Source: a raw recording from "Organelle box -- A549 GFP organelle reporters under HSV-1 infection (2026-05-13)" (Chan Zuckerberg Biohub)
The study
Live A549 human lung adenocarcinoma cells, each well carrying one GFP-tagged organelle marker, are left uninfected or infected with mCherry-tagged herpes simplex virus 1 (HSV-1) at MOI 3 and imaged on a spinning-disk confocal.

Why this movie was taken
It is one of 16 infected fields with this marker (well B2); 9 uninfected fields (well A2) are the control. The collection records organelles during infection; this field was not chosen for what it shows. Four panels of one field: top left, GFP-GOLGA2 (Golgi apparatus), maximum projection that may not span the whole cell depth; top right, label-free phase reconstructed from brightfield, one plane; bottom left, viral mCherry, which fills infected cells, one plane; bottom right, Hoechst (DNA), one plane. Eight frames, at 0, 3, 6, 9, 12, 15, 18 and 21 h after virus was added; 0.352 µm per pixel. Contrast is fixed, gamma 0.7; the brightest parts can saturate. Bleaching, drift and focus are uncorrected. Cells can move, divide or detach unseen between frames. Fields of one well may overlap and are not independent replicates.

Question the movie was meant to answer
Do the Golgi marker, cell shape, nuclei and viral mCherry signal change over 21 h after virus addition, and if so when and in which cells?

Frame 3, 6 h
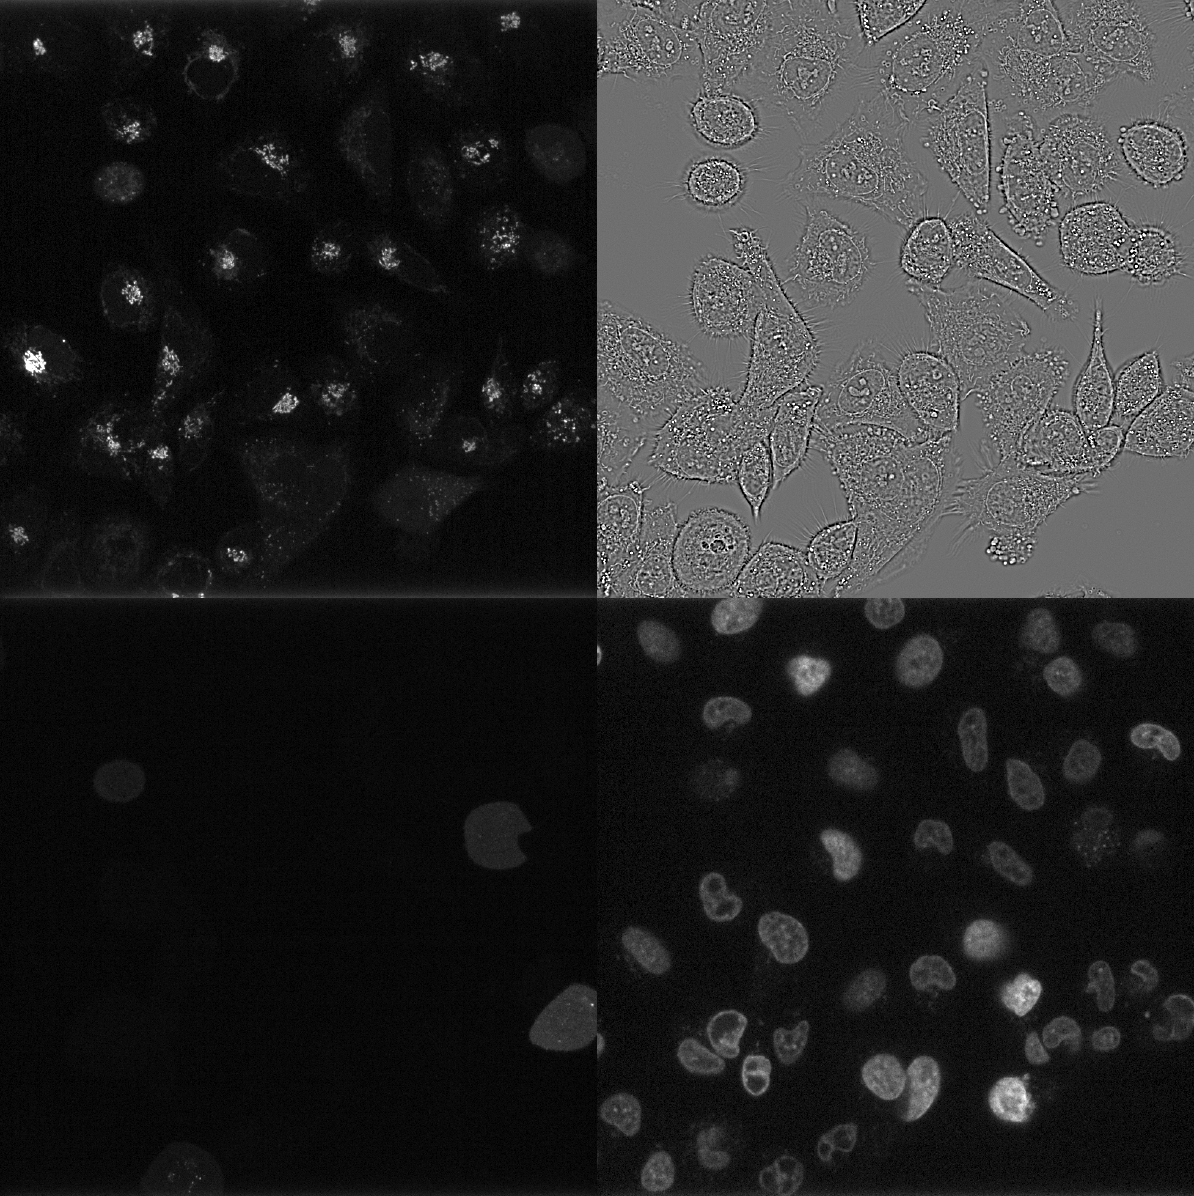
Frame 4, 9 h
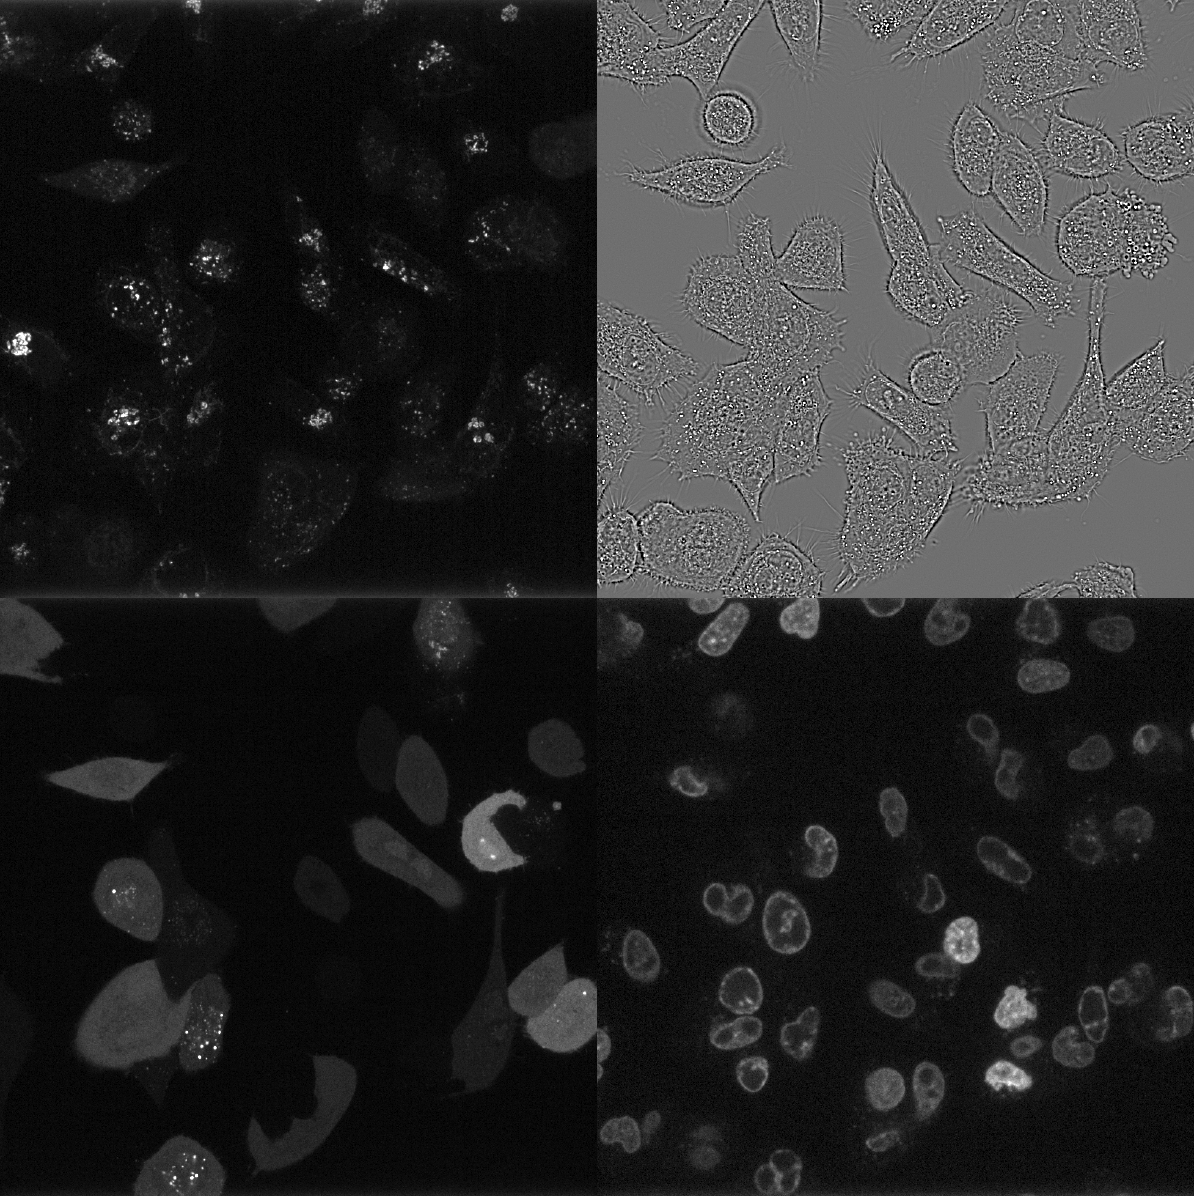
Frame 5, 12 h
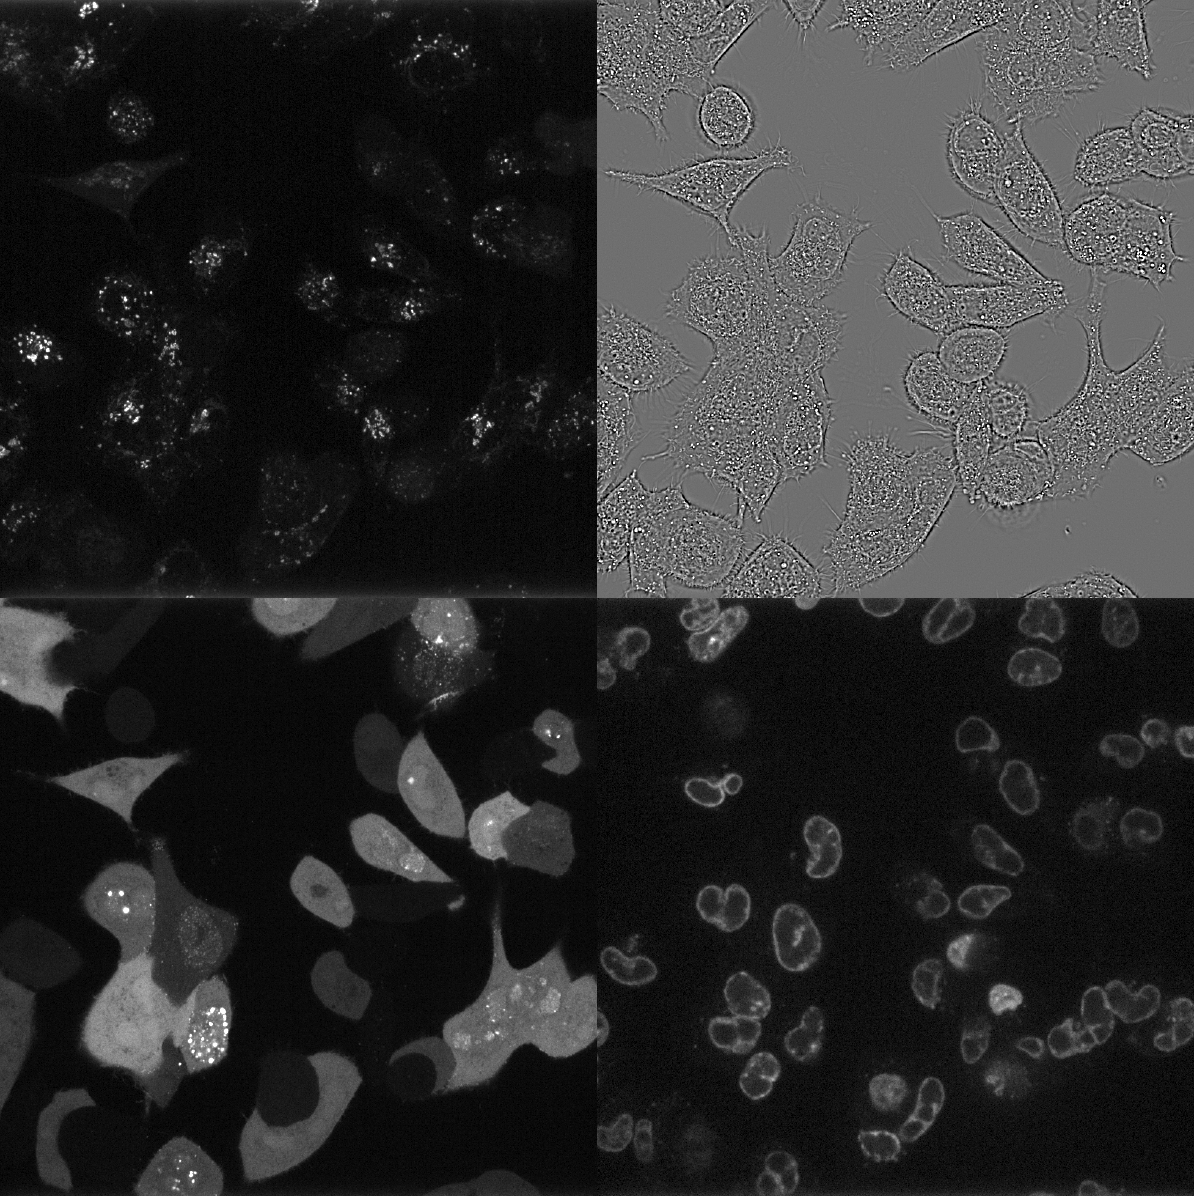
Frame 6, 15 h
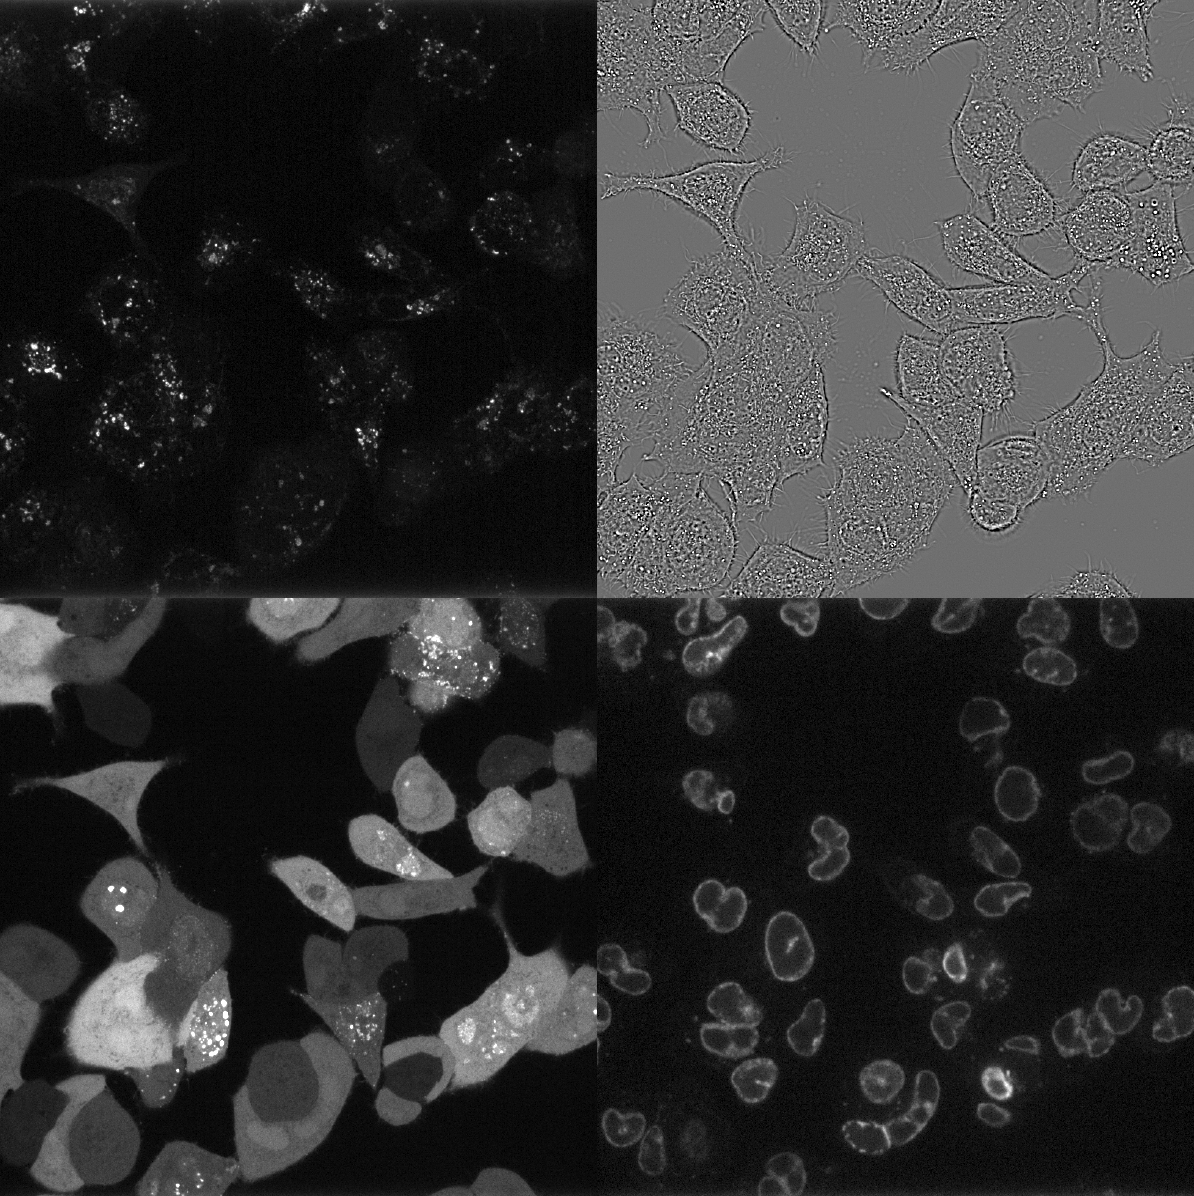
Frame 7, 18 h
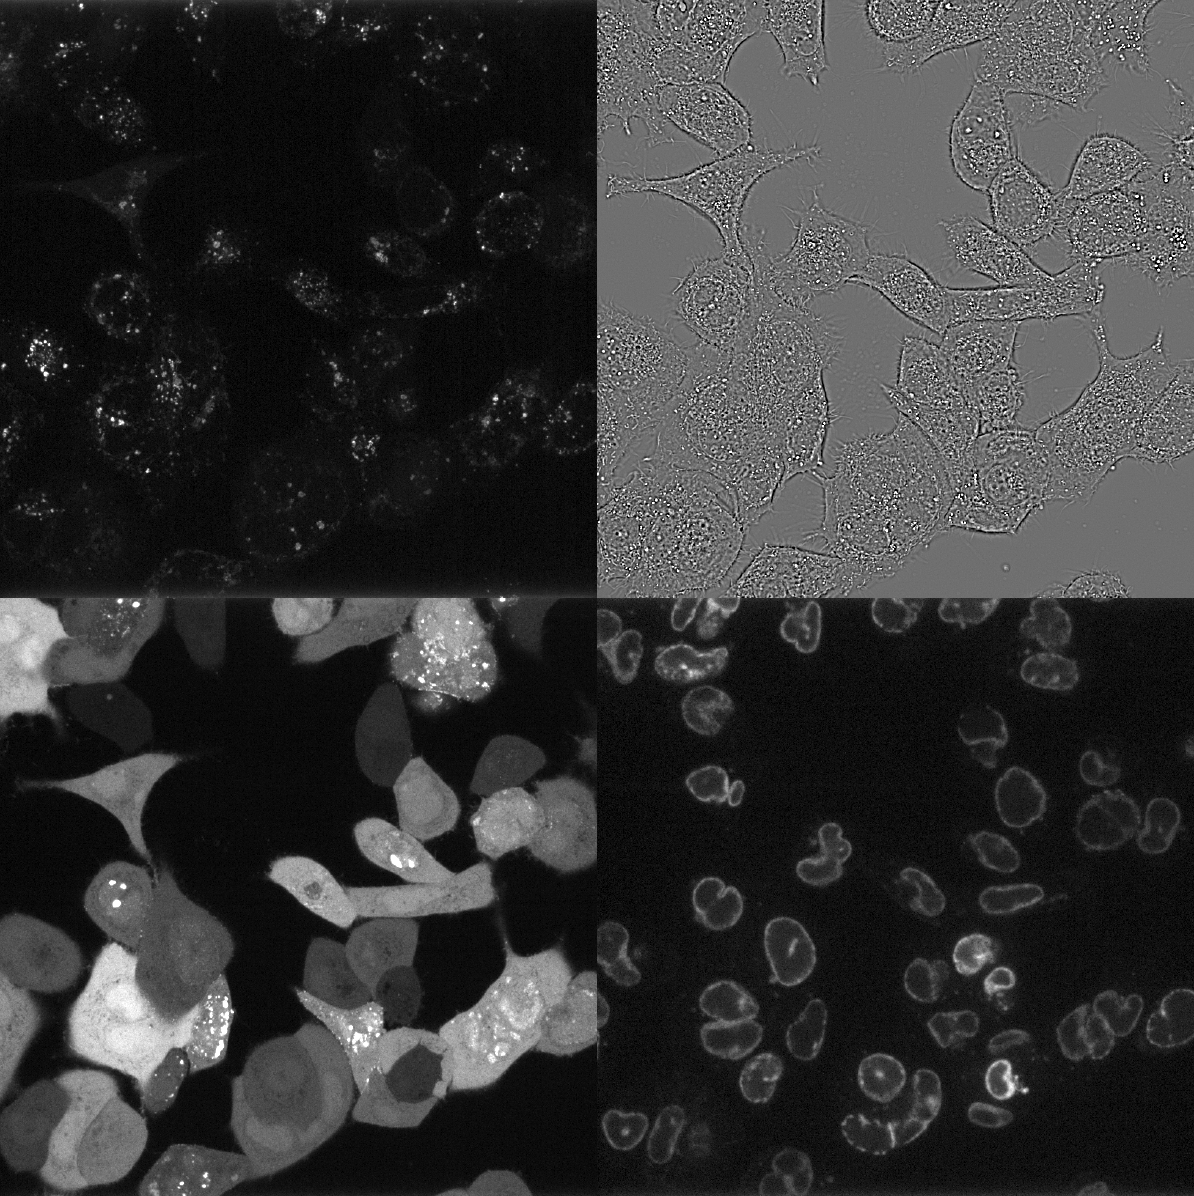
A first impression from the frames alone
A cell with a rimmed, lobed nucleus and scattered Golgi never shows clear viral mCherry. Frames: while almost every other cell becomes mCherry-positive, the place of this cell in the mCherry panel stays near background to 21 h, although its nucleus is rimmed and lobed and its GOLGA2 is punctate from about 9 h. Known: reporter expression can vary or be lost independently of viral replication. Inference: it may carry virus lacking or silencing the reporter, be stalled after early gene expression, or be responding to infected neighbours. If uninfected, it would mean that nuclear and Golgi changes can arise without viral expression in the same cell.

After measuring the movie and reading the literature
An infected-looking cell that stays dark for the virus reporter
In a herpes-infected culture, one cell's DNA moved to the nuclear edge and its Golgi broke up much as in its infected neighbours, yet no cell-filling red virus signal appeared in it over 21 hours; 2 of 125 measured nuclei in four fields of one well did this, and whether those cells are infected was not tested.

The test that would settle this claim, a stain for viral protein or genome in the dark cell, cannot be run here. Infection is inferred; what follows first is what was seen.

When herpes simplex virus replicates, its replication compartments push host chromatin to the nuclear edge (PMC6832731), and late in infection the Golgi fragments (PMC7948757). In this field nearly every cell ends up filled with viral mCherry, most with such nuclei. One spread, spiky-edged cell does not fill. Its mean mCherry stays within 0.4 grey level of cell-free background in all 8 frames, while other nuclei in the field read 25 and above at 21 h. Over four fields, 3 of 125 nuclei sit at background, with a gap to the dimmest positive.

Its Hoechst rim appears at 9 h and stays above the uninfected 99th percentile in 5 of 5 frames, though above the uninfected maximum in only 2. Its Golgi goes from one blob to seven between 6 and 9 h, and partly regathers by 21 h. The bean shape predates the rim, so lobing is not evidence. One to three very faint red specks appear late; their origin is unknown and trace viral expression is possible.

A binucleate cell in B_2_10 repeats the sequence. In B_2_2 a dark cell is rimmed by eye at 12 h but fails the index at 21 h; B_2_12 has none. The firm count is therefore 2 of 125 nuclei, in 2 of 4 fields of one well. Evidence against a tight link: only 4 of 20 dark nuclei are rimmed at 12 h, and 31 of 122 red nuclei at 21 h fail the index. Golgi blob counts overlap controls, and an earlier blob measure did not separate them.

Could processing have produced it? GFP is a maximum projection, so rounding can pack or spread Golgi blobs; mCherry and Hoechst are single slices, so signal in other planes is unseen. Gamma was undone for the Hoechst indices and pooled mCherry, but the black point is unknown. None of these readily makes one flat cell dark beside sharply filled neighbours for five frames.

I put infection without detectable reporter at about 80%. A missing or silenced cassette and a stalled infection fit equally; a bystander response is not excluded. The nearest paper opened, PMC12153267, already shows 25% of cells with an immediate-early but no late reporter. What remains new is the live nuclear and Golgi sequence in two such cells. Use: here, an mCherry-negative cell should not be assumed unaffected.

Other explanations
1. Uninfected bystander responding to neighbours (about 10%). For: no clear viral signal, and surrounded by infected cells. Against: rim and Golgi change follow the infected schedule. Needed test, not possible here: conditioned medium on uninfected cells, or viral antigen stain.

2. mCherry out of plane (about 2%). mCherry and Hoechst are single slices and the record does not state that they share a plane. Against: touching neighbours are sharply filled in the same frames, over five frames.

3. Tracking or neighbour mix-up (about 1%). Against: the nucleus moves only a few pixels from 9 to 21 h in an isolated cell and all panels agree. Identity before 6 h is less sure because the cell moved and contracted.

4. Display, threshold or focus artefact (about 3%). Dim nuclei at 25 grey are detected, and rising signals are seen. Hoechst focus sharpens from 0 to 9 h in this field and could exaggerate the rim; not tested separately, but uninfected fields contain in-focus nuclei without rims.

5. Generic stress, light or dye toxicity (about 4%). The cell stays spread to 21 h; two uninfected fields under the same imaging do not rim.

6. mCherry due only after 21 h is part of (b), not excluded.

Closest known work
Nearest: PMC12153267 (opened, passages): HSV-1 with immediate-early TagRFP and late Venus in HeLa, MOI 5, 24 h; 25% were TagRFP-positive and Venus-negative. Same: infected cells dark for one viral reporter. Differs: infection is proved by a second reporter, and the passages read are flow cytometry and proteomics, not organelle shape. What is left as new: only the live sequence of rim and Golgi break-up in 2 dark cells, with infection unproved.

PMC6570482 (opened): 45% of exposed cells ICP4-negative, read as abortive. Differs: no rimmed nuclei or broken Golgi described for them in the passages read.

PMC7948757 (opened): Golgi fragmented in all 12 cells at the last infection stage. Same change; stage there is assigned by reporters.

PMC6832731 (opened): Hoechst and EYFP-ICP4 live imaging; chromatin margination accompanies growth of replication compartments. Explains the rim.

PMC4234296 (opened): silenced GFP makes a recombinant KSHV reporter an unreliable infection marker. Different herpesvirus, latent.

PMC5138200 (opened): a limited number of HSV-1 genomes start expression per cell. Makes a cell run by a dark genome plausible.

PMC5378911, PMC5572415, PMC10374626: abstracts only.

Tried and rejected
A Golgi blob measure with a low fixed threshold failed to separate the visibly broken Golgi from controls: the target kept a largest share of 0.94-0.99 throughout. It was replaced, after seeing that result, by a relative threshold, so the Golgi numbers support what the eye sees rather than being an independent test. Nearest-neighbour tracking lost 5 of 8 dark, rimmed 9 h nuclei, so the lag from rim to mCherry is not measured. Twelve dark, rimmed nuclei at 6 h and the 8 at 9 h were not checked one by one. Edge nuclei were excluded, out-of-focus or touching ones may be missed or merged, so 2 of 125 is not a well-wide rate. Faint puncta overlap GFP puncta in part (pixel correlation 0.09-0.10 at 0-9 h, 0.12-0.37 at 12-21 h): bleed-through, uptake, autofluorescence or trace viral expression are not separated. Searches for HSV-1 reporter-negative remodelled cells, or bystander Golgi or chromatin change, found no direct match; ten searches do not prove absence.

